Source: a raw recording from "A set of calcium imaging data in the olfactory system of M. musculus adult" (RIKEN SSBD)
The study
In vivo two-photon calcium imaging of the adult mouse olfactory system, from sensory neurons to mitral/tufted (M/T) cells, comparing activity during nasal airflow (natural breathing, artificial sniffing or continuous flow) and during odors at several dilutions.

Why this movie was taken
It is one trial of a concentration series that also includes a blank and other dilutions of benzaldehyde and valeraldehyde mixtures. A living, tracheotomized mouse gets artificial sniffing, one cycle per 0.6 s (inferred). GCaMP3 reports calcium in M/T cells (dendrites in glomeruli, inferred). Odor: mixture containing benzaldehyde, 1:2700 (inferred from the file label; proportions unknown). Stimulus times are not recorded; onset near 55 s is inferred from other sampled trials, and offset is unknown. Both panels show the same 509 x 24 µm strip. Top: fluorescence, lightly smoothed. Bottom: dF/F against the mean of 48-53 s, 4 µm blur: black no change, red +30%, yellow +80%, white +150% or more, blue -25%, cyan -50%. 207 frames, 0.106 s apart, each the mean of 3 scans, cover 48.0-69.8 s of a 73 s recording. No motion or bleaching correction, so drift or bleaching can appear as dF/F change; detector offset was not subtracted.

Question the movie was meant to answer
Does calcium in the M/T layer change during sniffing and around the inferred odor time at this dilution, and if so where, when and in which direction?

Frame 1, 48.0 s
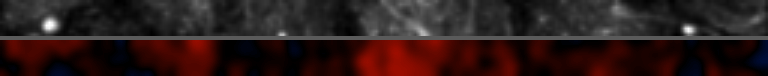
Mitral and tufted cells are the output neurons of the olfactory bulb. Each normally sends one apical dendrite into a single glomerulus, where its tuft receives glutamate from sensory axons that share one odorant receptor, while periglomerular and other interneurons provide inhibition. Known work shows that sensory neurons can also respond to the mechanical force of airflow, to an extent that differs between glomeruli [PMC13116878], so sniffing alone can drive glomeruli rhythmically. Here the tracheotomy separates nasal airflow from breathing, and the experiment asks whether a dilute benzaldehyde-containing mixture adds to, reshapes or suppresses that drive. GCaMP3 reports calcium entering through synaptic and voltage-gated channels, and its slow decay smooths the 0.6 s sniffs.

The network is in its pre-odor state, but it is not silent. Fine neurites fill patches of neuropil separated by darker gaps, probably glomerular tufts, and the few compact bright bodies, 6-8 µm across in this plane, may be tufted cell somata. Calcium is about 15% above its baseline mean in the central patch, which is roughly glomerulus-sized, and about 10% above in two patches on one side of it, while the gaps stay near baseline. This uneven pattern fits sniff-driven or spontaneous activity in particular glomeruli, although one frame cannot establish rhythm and early bleaching could contribute.

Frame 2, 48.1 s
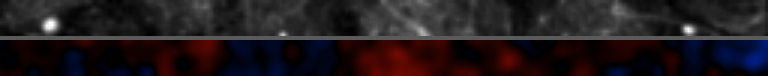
The raised calcium is ebbing across most of the strip, as expected if one volley of input has passed and the dendrites are now clearing calcium. The central tuft, still the most active, falls from about 15% to 9% above its mean, while the weaker patches drop to near or slightly below theirs. Pumps and exchangers would remove the calcium, and GCaMP3's slow unbinding would spread the fall over several frames. A shared decline across separate patches suits a common drive such as the sniff cycle, but a single step of one-sixth of a cycle cannot show rhythm.

The dim neuropil at the far end reaches the lowest level, about 4% below its mean, although its fall of about 5% is no larger than the central tuft's. It may simply be further through the same cycle, so inhibition is not needed to explain it. The bleaching I raised earlier is too slow to explain a drop within 0.1 s.

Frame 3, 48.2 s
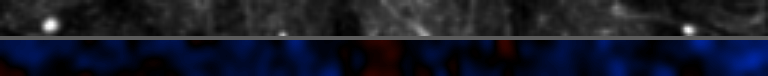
Mitral and tufted cell dendrites keep losing calcium, and the fall now spans nearly the whole strip. The central tuft drops from about 9% above its mean to the mean itself, while most other neuropil sits roughly 4-8% below. Because that mean averages several sniffs, values below it need not mean inhibition; they could simply be the trough between volleys of sensory input. Two successive declines fit a sniff-locked cycle better than one did, but only a renewed rise about 0.6 s after the last peak would support it.

The central tuft stays among the highest, probably because it started highest. The dim gaps between patches change by only a few percent, much less than the tufts they separate. An axial movement of the brain that dimmed everything together would be expected to affect both, so the fall probably reflects calcium in the dendrites. The bright bodies also hold their positions.

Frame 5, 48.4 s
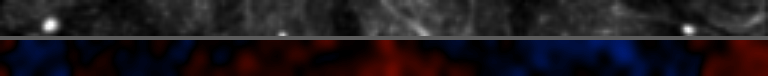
The decline has bottomed out, and mitral and tufted dendrites are loading calcium again. The central tuft touched a trough just below its mean at 48.3 s and now lies about 6% above it. A new volley of sensory input would do this: a trough about 0.3 s after the earlier high is half of a 0.6 s sniff. It is still one turn, so rhythm remains unproven.

The glomeruli do not turn together exactly. The far end reaches its trough first, at 48.2 s, about 9% below its mean, and has already swung to about 7% above. The neuropil between it and the central tuft also turns at 48.3 s, but from a deeper trough of about 8% below, and is still about 4% below as it climbs. Glomeruli are known to differ in the latency of their inhalation-linked input by tens of milliseconds or more [PMC8059884], so the far end may simply lead by about 0.1 s. Its reversal makes lasting inhibition there unlikely. Its dim, curved neurites also look clearer now, which fits higher calcium, though a small focal shift could add to the swing.

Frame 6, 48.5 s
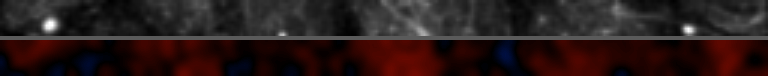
Mitral and tufted cells are now loading calcium across nearly the whole strip. The neuropil between the central tuft and the far end climbs from about 4% below its mean to 5% above in one frame, which shows that it was riding the same upswing from a lower trough and makes sustained inhibition there unlikely. The central tuft's calcium reaches about 10% above its mean, and patches on both sides of it rise by about 5-7%.

The renewed high comes about 0.5 s after the first frame's high, close to one 0.6 s sniff, so a shared sensory volley is now more plausible, though one cycle is not yet a rhythm. The gaps on either side of the central tuft stay within a few percent of their means, which argues against uniform brightening of the whole field by movement.

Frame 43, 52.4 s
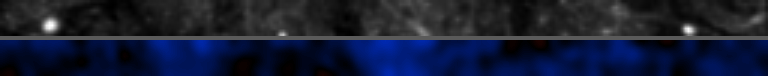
Mitral and tufted cells have kept up small calcium rises and falls through more than six sniffs before the inferred odor time, with no sustained activation. The cycles recur every 0.6 s, matching the artificial sniff, so the rhythm that one early cycle could only suggest is now established. In the latest one, dendrites across much of the strip load calcium from a trough near 51.9 s to a peak near 52.1 s, then fall below their mean by 52.4 s. The tufts swing several times more than the gaps between them, and the bright bodies move sideways by only about 0.1 µm. Rhythmic sensory drive therefore explains the cycle better than brain movement, although slight axial movement could contribute.

The balance between glomeruli varies from sniff to sniff. The central tuft now peaks only about 5% above its mean and dips about 12% below, while the neuropil beyond it and the end tuft on the opposite side reach about 12%. At 51.6 s, one sniff earlier, the central tuft was the higher. Its early lead was therefore not a fixed preference, and this quick alternation suits variable sensory drive or local inhibition better than bleaching or slow focal drift.

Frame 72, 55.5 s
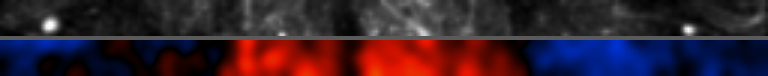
Mitral and tufted cells in two neighbouring glomeruli have abruptly loaded calcium, probably as sensory neurons deliver a strong new volley. The preceding sniff lifted the central tuft only about 7% by 55.1-55.2 s and then ebbed to about 8% below its mean. Within one frame, that tuft and the one across the gap jump to roughly 25% above their means. Glutamate-driven synaptic and voltage-gated calcium entry could act this fast, and the timing suits the inferred onset near 55 s, though one frame cannot show a sustained response. The two jumps may have different causes. In the blank trial from this mouse the central tuft also jumps, about one frame later, whereas its neighbour does not respond. Odor is therefore the better explanation for the neighbour, while a change in airflow or residual odor when the valve switches could start the central response.

The rise stops at glomerulus-like borders, and the gap changes little, as expected if each receptor type feeds its own glomerulus. Stable somata and unequal changes argue against focal shift as the main cause. Neuropil beyond the central tuft remains about 12% below its mean, but it has lain low for the last two sniffs and does so in the blank too, so this is not an odor-driven loss.

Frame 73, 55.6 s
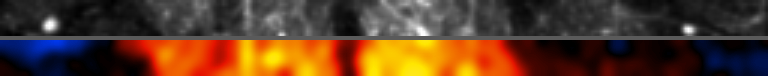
Sensory drive is still building in the responding glomeruli and now recruits a third patch of dendrites. The central tuft and its neighbour across the gap more than double their rise, to about 60-70% above their means, with individual neurites brightening in both. The neuropil on the neighbour's outer side jumps from near its mean to about 45% in one frame, so it lags by about 0.1 s. It is probably a separate glomerulus whose sensory neurons bind the odor more weakly or receive it later, although slower dendrites of the same glomerulus could also do this. Neither this patch nor the neighbour responds in the blank trial, so both probably report odor; the central tuft responds there too, to about 50%, so part of its rise probably comes from airflow or residual odor.

Neuropil beyond the central tuft climbs from about 12% below its mean to 5% above, which argues against lasting inhibition there and fits an ordinary upswing. The gap rises only weakly, perhaps from out-of-focus dendrites. At the opposite end, neuropil around the soma loses calcium instead, sliding from about 7% above its mean at 55.2 s to 12% below, which could be inhibition beginning as its neighbours are excited. With the somata in place, this selectivity favours synaptic input over movement.

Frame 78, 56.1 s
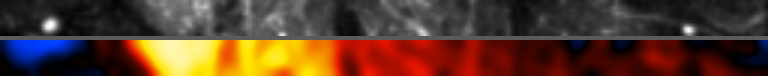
Odor-driven input has split the responding glomeruli into different time courses. The third patch, the late starter, becomes the strongest, with dendritic calcium climbing from about 45% to 75% above its mean by 55.7 s, pausing near 90%, then stepping up again to about 110%. My suggestion that its sensory neurons bind the odor weakly now looks wrong; longer latency fits better. The adjoining tuft sags to about 50%, then rebounds at 56.0 s to about 75%. This joint second step comes about 0.5 s after the first volley, so a new sniff probably adds calcium before GCaMP3 has recovered.

The central tuft peaks at 55.7 s, then drops from nearly 80% to under 25% by 56.1 s without joining that step. In the blank trial it makes a similar brief peak and fall at the same time, so most of this transient need not be an odor response; a switch in airflow, followed by adaptation or periglomerular inhibition, could produce it. Its neurites stay in place while neighbours brighten, so focal shift is an unlikely cause.

Neuropil around the soma beyond the third patch has sunk to about 16% below its mean. It has missed its expected sniff peak, lies deeper than any pre-odor trough, and shows no such dip in the blank. A fall this abrupt is not bleaching, and inhibition or lost input during the odor is more likely.

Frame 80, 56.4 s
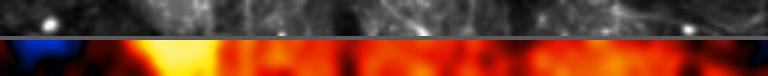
Activity is spreading to mitral and tufted cell dendrites that barely joined the first volley. Neuropil beyond the central tuft reached only about 17% above its mean at 55.8 s; it now loads calcium from near 10% to about 25% at 56.3 s, then to about 40%, with individual processes brightening. This exceeds its pre-odor peaks, which never passed about 13%, so a glomerulus that responds mainly on the second volley is likely. The blank trial recruits the same neuropil at almost the same time, to about 35%. A slow-building response to the airflow switch or residual odor could therefore explain much of it, and weak receptor binding need not be invoked.

The central tuft also climbs again, from about 23% to nearly 40%. Adaptation had therefore not ended its calcium entry; it is now loading on a later phase of the sniff than the early pair. Meanwhile, its neighbour across the gap falls from about 75% to 40%, and the third patch eases only from about 110% to just under 100%, so its input probably lasts longer. Opposite changes beside stationary somata make focal shift an unlikely main cause. Neuropil around the soma beyond the third patch begins to recover, from about 16% to 8% below its mean.

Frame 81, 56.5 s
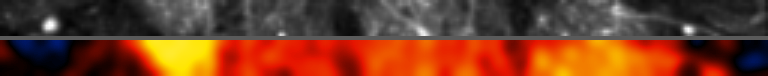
Glomeruli are now loading and clearing calcium on different phases of the sniff. In the late-responding neuropil beyond the central tuft, mitral and tufted dendrites are still gaining calcium, from about 40% to just over 50% above their mean, and the central tuft edges up to about 42%. Meanwhile, the third patch drops from just under 100% to about 80%, and the tuft beside it slips to just above 30%. Input probably still outpaces calcium clearance in the late group, while the early group is between volleys, with slow GCaMP3 unbinding keeping its signal high. Before the odor the third patch rose and fell together with the central tuft, so odor has probably shifted its input within the sniff. The opposite directions argue against a shared focal shift.

Neuropil around the soma beyond the third patch recovers from about 8% to 3% below its mean, ending a dip that lasted about a second. That outlasts a sniff and was twice as deep as the pre-odor troughs, so it is more than the earlier flicker; brief inhibition at odor onset is a plausible cause.

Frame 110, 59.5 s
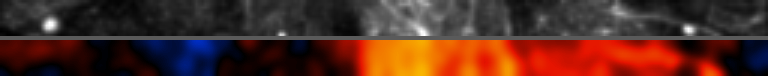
The response has been handed from one group of glomeruli to another. The third patch, earlier the strongest, has lost calcium sniff by sniff: its successive peaks fell from about 97% at 56.8 s through 57% at 57.9 s to 18% at 59.1 s, and it now lies about 8% below its mean. The tuft beside it faded in parallel and is also near its mean. My suggestion that the third patch receives the longer-lasting input no longer holds.

The central tuft instead dominates. It sagged to peaks near 40%, then grew again, loading calcium from about 30% to 60% within this sniff. The late group beyond it cycles between roughly 20% and 30%. In the blank trial the central tuft gives only small sniff-sized peaks at this stage, so its renewed strength probably depends on odor. The early pair now peaks about 0.3 s, half a sniff, away from the central tuft. Separate phases of sensory input could do this, and a movement affecting all the tissue would not. Receptor adaptation or lateral and periglomerular inhibition may have quieted the early group. Odor offset is unlikely yet, since responses in the stronger odor trials last until about 62 s.

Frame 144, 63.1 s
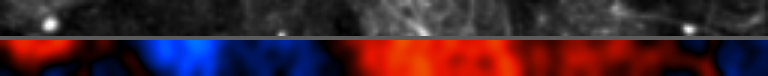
The two early-responding glomeruli have moved from losing their odor gain to sitting below their pre-odor mean. Calcium in the third patch sank until about 62 s and now stays about 23% below its mean, with almost no sniff modulation. The tuft beside it kept small sniff peaks until about 61.5 s, then lost them and settled about 8% below. A different sniff phase therefore cannot explain their low signal. The blank trial shows no such loss, whereas all three other odor trials checked do, so bleaching or a chance drift is unlikely. Known work finds that suppressed mitral and tufted calcium is nearly always matched by reduced glutamate input [PMC8059884], so lost sensory drive through receptor adaptation is a good candidate, though inhibition remains possible.

Sensory volleys still drive the central tuft, whose peaks held near 60% until 62.4 s and have just dropped to about 50%, with troughs near 30%. The late group beyond it now peaks at only about 20% and drops to its mean between sniffs, so its input is waning. Neuropil around the soma beyond the third patch has reversed from its earlier low: its sniff peaks jump at 61.8 s from about 13% to 22-28% above its mean. Responses in the blank and the strong odor trials end at nearly that moment, which suggests odor offset, so this may be release from inhibition.

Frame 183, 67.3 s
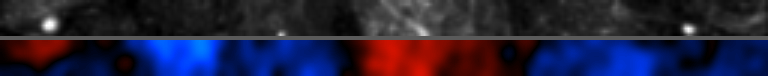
Excitation is now fading in the remaining active glomeruli, while sniff-linked drive persists in the central tuft. Its mitral and tufted dendrites now cycle from about 3% above their pre-odor mean at 66.8 s to 25% at 67.2 s, down from 30% to 50%. The swing per sniff has therefore stayed near 20%, but the calcium level beneath it has dropped. Odor offset, which other trials of this series place near 62 s, could remove the sustained part while airflow, or remaining odor, still delivers a volley each sniff; receptor adaptation or inhibition could add to this.

The late group has gone further. Its peaks fell below its mean at about 64.7 s, and it now cycles between about 10% and 16% below, as the early responders did before, though it keeps its sniff rhythm. This sag follows odor in all three other odor trials checked but not the blank, so inhibition after excitation or lost tonic input is more likely than bleaching. The third patch stays about 25% below its mean without deepening. Neuropil around the soma beyond the third patch has also lost most of its gain, peaking near 10%, so its late rise was transient. The somata remain within about half a micrometre of their starting positions.

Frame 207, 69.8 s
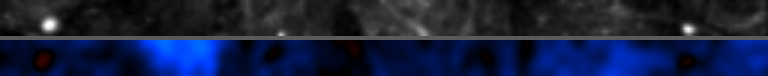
The network has settled close to its pre-odor state, leaving airflow-linked cycling and one deep, lasting depression. The central tuft has lost nearly all its odor gain: its mitral and tufted dendrites rise from near their pre-odor mean to about 13% above it at 69.5 s, then fall about 6% below by 69.8 s. This last volley is weak, but the one at 69.0 s still lifted the tuft by about 24%, so volley strength varies from sniff to sniff rather than steadily declining. On average the cycling matches its pre-odor size, as expected if odor has gone and airflow remains.

The late group also rises with this sniff, from about 15% below its mean almost back to it, so its lowered calcium does not reflect complete silencing. The tuft beside the third patch recovers to about 5% below and regains faint sniff modulation. Only the third patch stays about 25% below, scarcely modulated. The blank trial shows no such loss, and the same patch is left below its mean in all three other odor trials checked, so local drift or bleaching is an unlikely cause. Its sensory input probably remains adapted, or inhibition persists, for several seconds after the odor has ended.

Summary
Mitral and tufted cells gather receptor-specific sensory input in glomerular dendrites, while local interneurons can curb it. Before the inferred odor time (48-55 s), their calcium rose and fell by about 5-15% every 0.6 s, driven probably by airflow on each sniff. At 55.5-55.6 s, the central tuft and its neighbour across the gap loaded calcium abruptly, and the third patch followed about 0.1 s later. The third patch reached about 110% above its mean by 56.1 s, while neuropil beyond the central tuft joined strongly only at 56.3-56.5 s, and neuropil around the soma at one end dipped for about a second. By 59.5 s the early pair had returned to near their means, but the central tuft reached 60% again. The third patch then sank over about 2 s to a plateau near 25% below its mean, while the central tuft kept cycling at 63-67 s and faded by 69.8 s. The blank trial also excites the central tuft briefly and the late neuropil more slowly, but not the early pair's other members, the neighbour and third patch. Airflow or residual odor, receptor affinity, adaptation and inhibition probably shaped these separate time courses.

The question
Yes, calcium changes both with sniffing and around the odor time. Before odor it cycles at 1.67 Hz, in step with the 0.6 s sniff, in tufts much more than in gaps, so movement is not the main cause. At 55.5-55.6 s the neighbour and third patch rise to about 60-110%, and they stay silent in the blank, so this rise is the clearest odor response. The central tuft's first jump and the late neuropil's recruitment at about 56.4 s also occur in the blank, at 53% and up to 45%, so much of them cannot be credited to odor; the central tuft's renewed rise to 60% at 59-62 s has no counterpart there. Direction then diverges: the third patch falls below its mean from about 59.5 s and stays there, the neighbour and late neuropil end 5-15% below, and neuropil around the soma dips at onset and rises after 61.8 s. Offset near 62 s is suggested by other trials. One trial per dilution, without recorded stimulus times, cannot establish dose dependence or separate true inhibition from lost input, and the detector offset makes the percentages approximate.

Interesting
First, the most strongly excited patch becomes the most depressed. It crosses its mean near 59.5 s, sinks until about 62 s, then holds near 25% below with its sniff modulation almost abolished. The blank shows no loss and all three other odor trials checked do, so I am fairly confident that it is neural. Suppressed calcium in these cells usually accompanies reduced glutamate input [PMC8059884], which favours adapted sensory neurons over lateral inhibition. Imaging sensory terminals and dendrites together, with a GABA-receptor blocker, would test it.

Second, odor shifts the early pair within the sniff. Before odor the third patch cycled in step with the central tuft; from 56.2 to 61.6 s it and the neighbour peaked about 0.25-0.3 s, nearly half a cycle, away from it. Phase might therefore carry odor information alongside amplitude. I am fairly confident of the shift in this trial. Repeats with timed odor delivery, and each odorant alone, would test its reliability.

Third, the central tuft's swing per sniff stayed near 20% between 62.4 and 67 s while its underlying calcium fell. Phasic and sustained drive may be separable. I hold this tentatively, because GCaMP3 is slow. Varying sniff rate and switching to continuous flow, with a faster indicator, would test it.

